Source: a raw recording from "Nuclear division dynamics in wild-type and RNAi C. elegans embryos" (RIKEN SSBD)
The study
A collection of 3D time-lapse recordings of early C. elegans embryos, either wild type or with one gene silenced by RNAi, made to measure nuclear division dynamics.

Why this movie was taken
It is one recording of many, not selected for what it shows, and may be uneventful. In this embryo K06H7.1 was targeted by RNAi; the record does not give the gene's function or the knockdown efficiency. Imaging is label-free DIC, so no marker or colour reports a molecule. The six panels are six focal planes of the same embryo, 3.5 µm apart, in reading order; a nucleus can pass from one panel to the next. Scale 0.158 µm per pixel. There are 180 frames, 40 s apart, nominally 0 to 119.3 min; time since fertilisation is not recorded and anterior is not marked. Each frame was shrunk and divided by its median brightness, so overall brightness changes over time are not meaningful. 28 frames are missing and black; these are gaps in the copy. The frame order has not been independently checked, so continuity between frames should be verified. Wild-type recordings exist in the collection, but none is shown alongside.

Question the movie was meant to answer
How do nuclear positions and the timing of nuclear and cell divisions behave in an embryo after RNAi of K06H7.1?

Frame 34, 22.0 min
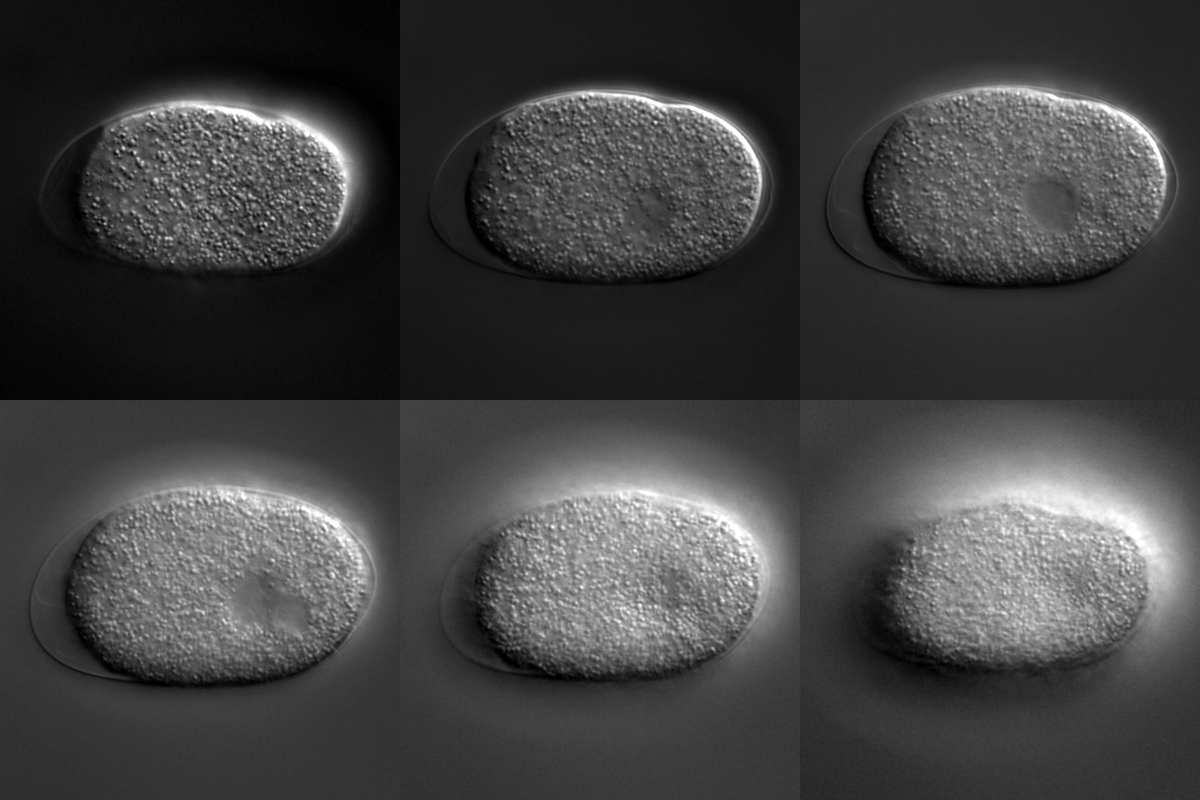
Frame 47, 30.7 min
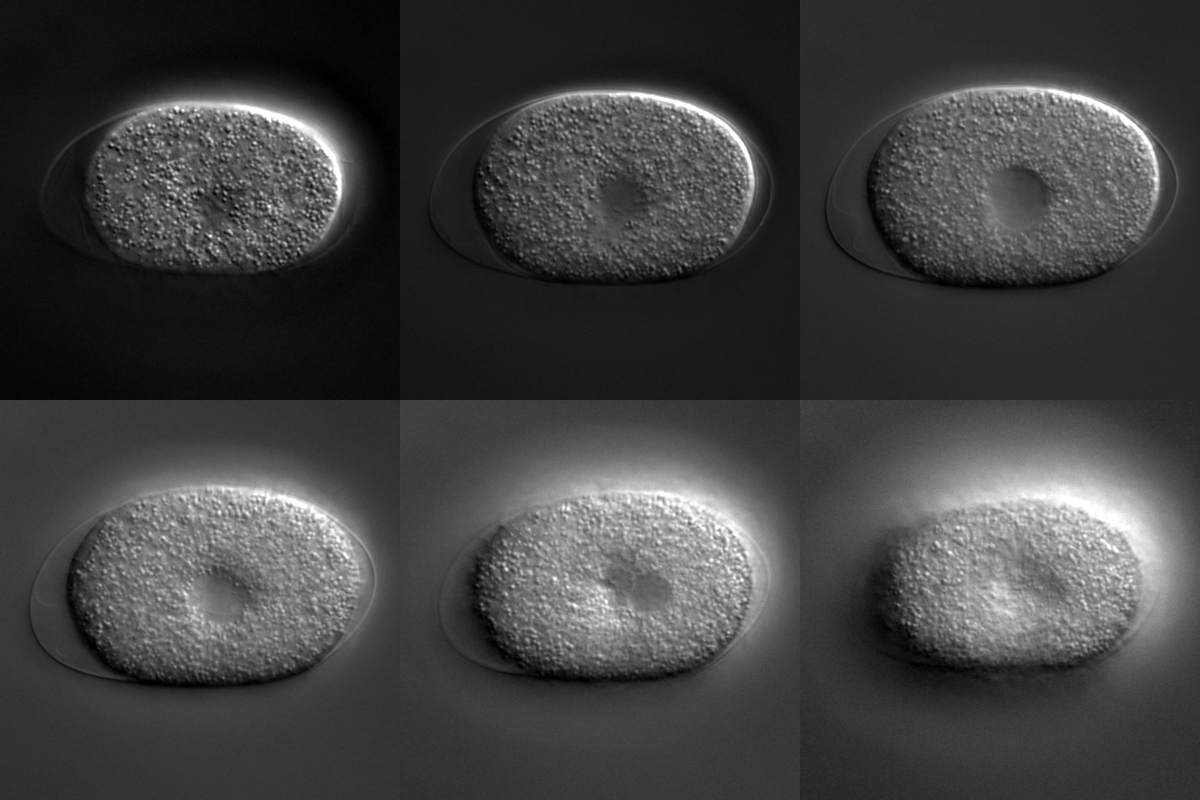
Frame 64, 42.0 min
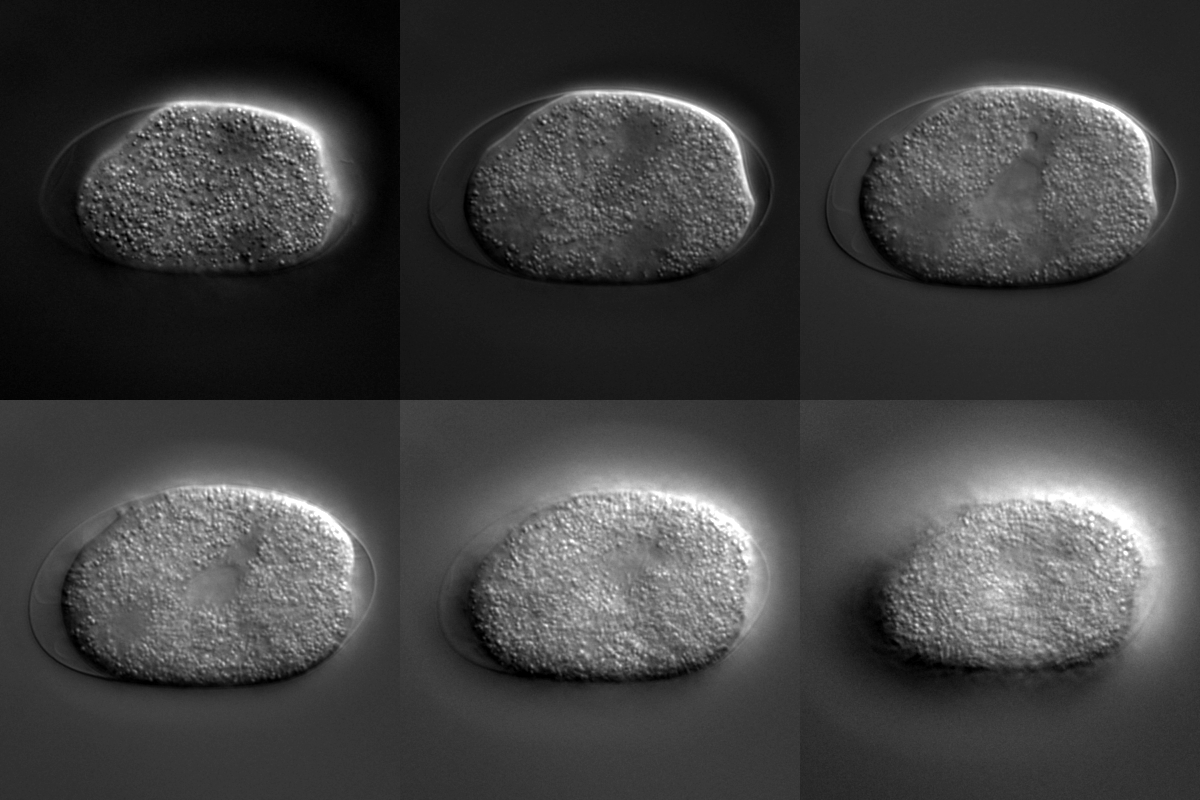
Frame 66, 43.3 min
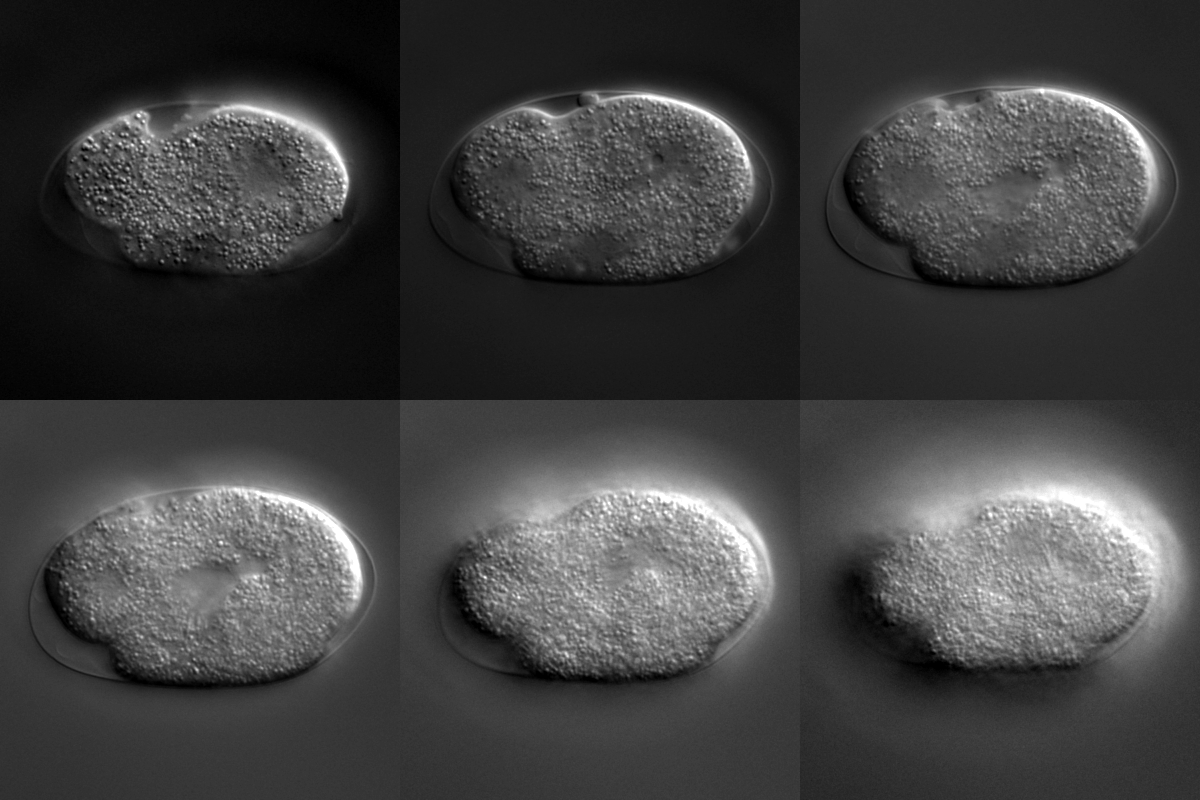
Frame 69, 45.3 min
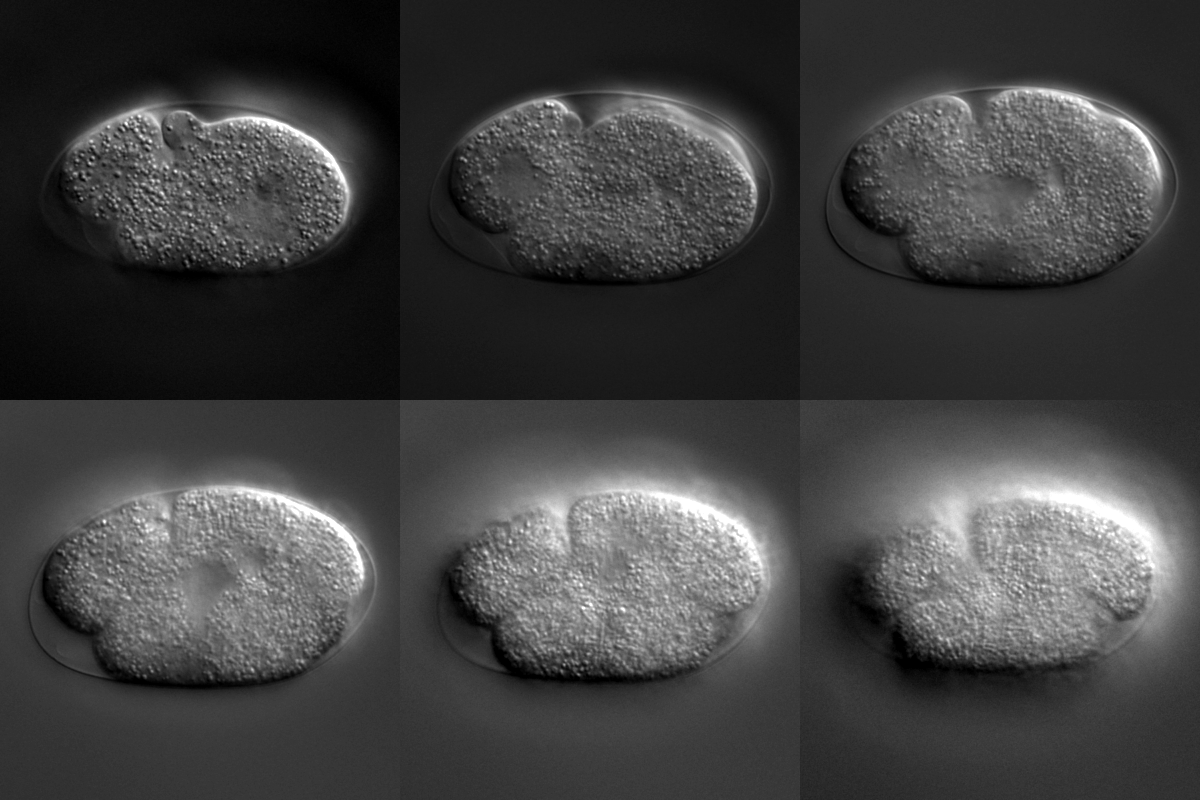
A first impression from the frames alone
The posterior cortex contracts late in every cycle, at about the same place. Seen: a one-sided notch forms on the posterior-half flank at 16.7-22 min. A rounded posterior lobe is pinched out at 53-54 min, and a very similar lobe at 89-92 min; each then flattens. Measured from the apparent envelope breakdowns (about 6.7, 42 and 76 min), these events come roughly 10-16 min later in all three cycles. In wild type, zygotic contractility outside cytokinesis is mainly anterior. Inference: a cell-cycle-timed wave of RhoA and actomyosin may recur on a cortex that keeps, or has inverted, a polarity landmark, without a spindle midzone to place it. The notes treat the three episodes separately, but they may be one repeated program. The free space at that end of the eggshell is a simpler alternative.

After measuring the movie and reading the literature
Uncut worm embryo repeatedly furrows near one end
In one K06H7.1 RNAi worm embryo that never divides, indentations form near the same end in 3 of 3 nuclear cycles, but larger or matching furrows form elsewhere in two of those cycles and the three events fall at different times relative to when the nuclei re-form, so a single repeating cortical program is not established.

Tests the claim needs but that cannot be run here: a second K06H7.1 embryo, myosin or PAR markers, and removal of the eggshell. Furrow-to-clear-zone distance was not measured, so the aster account below rests on viewing.

This one embryo does not cleave. It starts with a deep furrow that is gone by about 4 min while a nucleus moves toward the centre, resembling the pseudocleavage furrow of a wild-type movie. Nuclei then break down and re-form three times without completed division. Left is probably anterior, because the nucleus comes from the left and the main eggshell gap opens there, as at the apparent anterior end in 4 of 4 wild-type embryos; nothing marks the axis.

Posterior-third indentations occur in 3 of 3 cycles, starting about 10-11 min after envelope breakdown judged by eye. A shallow one-sided notch, up to 1.4 µm, lasts from frame 25 to 37. Lobes with notches up to 3.7 µm form at frames 78-87 and 132-144. Most notches lie at 0.69-0.82 of shell length; in plane 1 of cycle 2 the bottom notch reaches 0.87. These agreements favour the first reader.

Three results go against one program. Onset relative to visible nuclear re-formation is about 0, about +2 to +5, and about -9 to -13 min. In 2 of 3 cycles, furrows as large or larger form outside the posterior third: at 0.38-0.48 in cycle 2, and at 0.22-0.28 in cycle 3 in the same frames as the lobe. The posterior also indents in interphase, frames 96-104.

Failed cytokinesis with late contraction is my preferred account, but only moderately. Clear zones beside the furrows are seen for 1 of the 3 target events, cycle 3. The cycle 1 notch and cycle 2 lobe are not explained by it directly. The eggshell gap is a weak sole cause, as it is larger at the opposite end in most valid windows, but nearly equal during the cycle 3 lobe.

Processing: no projection or averaging is involved, since each panel is one focal plane at one time. Shrinking and median division change brightness, not outline. Black frames hide some onsets, and six planes can miss or exaggerate a furrow's depth. Shapes persist over many frames and several planes, so these steps are unlikely to have produced them.

The nearest paper opened is PMC9799973, on ectopic and centralspindlin-independent furrows in this zygote; what is left is a description of one embryo over three cycles. The dataset record is silent and searches found no paper on the recording. Cause and mechanism are untested.

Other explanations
1. One cell-cycle-timed contraction program on a retained posterior landmark (about 15%). For: 3 of 3 similar delay from breakdown (about 10-11 min) and overlapping position. Against: offset from nuclear re-formation differs by up to about 18 min; an anterior twin in cycle 3; larger furrows elsewhere in cycle 2; an extra posterior indentation in interphase. Tests it needs (myosin or PAR markers, replicates, shell removal) cannot be run here.

2. Eggshell gap sets the place (about 12%). Against: where the edge measure was valid the gap is larger at the opposite, left end in most windows (about 5-8 versus 2.5-5 µm), although the two are nearly equal during the cycle 3 lobe (4.6 versus 4.0 µm). Values of 23-27 µm were nucleus interruptions and discarded. Not excluded as an influence on where bulges can show.

3. Delayed relaxation or migration of earlier cycle 2 furrows (about 10%, cycle 2 only). For: a crease near the right pole at frames 74-76 precedes the lobe; top notches lie further right from frame 65 to 95. Against: notches at 0.58 and 0.77 coexist at frames 79-81.

4. Artefact of projection, averaging, excerpting, focus or frame order (about 1%): see full report.

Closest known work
PMC9799973 (eLife 2022, opened by keyword passages), the nearest. Same: ectopic and centralspindlin-independent furrows in one-cell C. elegans embryos, placed by centrosome inhibition of cortical contractility. Different: fluorescent markers, other genes, first cycle only in the passages read; the ectopic furrow with mispositioned spindles is anterior. Left as new: only a description of posterior-third indentations in three successive cycles of one uncut embryo.

PMC10627822 (enucleated embryo, opened by keyword passages). Same: repeated centrosome cycles in one uncut embryo with failed cytokinesis, and myosin-dependent centrosome movement late in the cycle. Different: no chromosomes; passages read do not describe lobes.

PMC7401816 (abstract only). Same: aster-driven polar relaxation. Different: does not concern repeated failed cycles.

PMC5636809 (abstract only). Same idea: cell-cycle-timed RhoA contraction. Different: starfish oocyte.

PMC7349700 (abstract only). Same: unilateral furrows between aster domains in multinucleate cells. Different: Dictyostelium.

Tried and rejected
Two texture segmentations leaked into the bright rim and eggshell and were dropped. A cortical-band deviation map recovered the obvious furrows at frames 65-76 and 135-144 but did not isolate the weak cycle 1 notch. A convexity detector recovered the furrows at frames 1-6, 65-72, 78-87 and 135-142 but mostly missed the cycle 1 notch, so a direct top-edge measure was used. The mid-line gap measure failed where the nucleus interrupted texture. Not run: furrow-to-clear-zone distance, the notch measure on wild type, planes 5-6, and a shell-drift measurement.

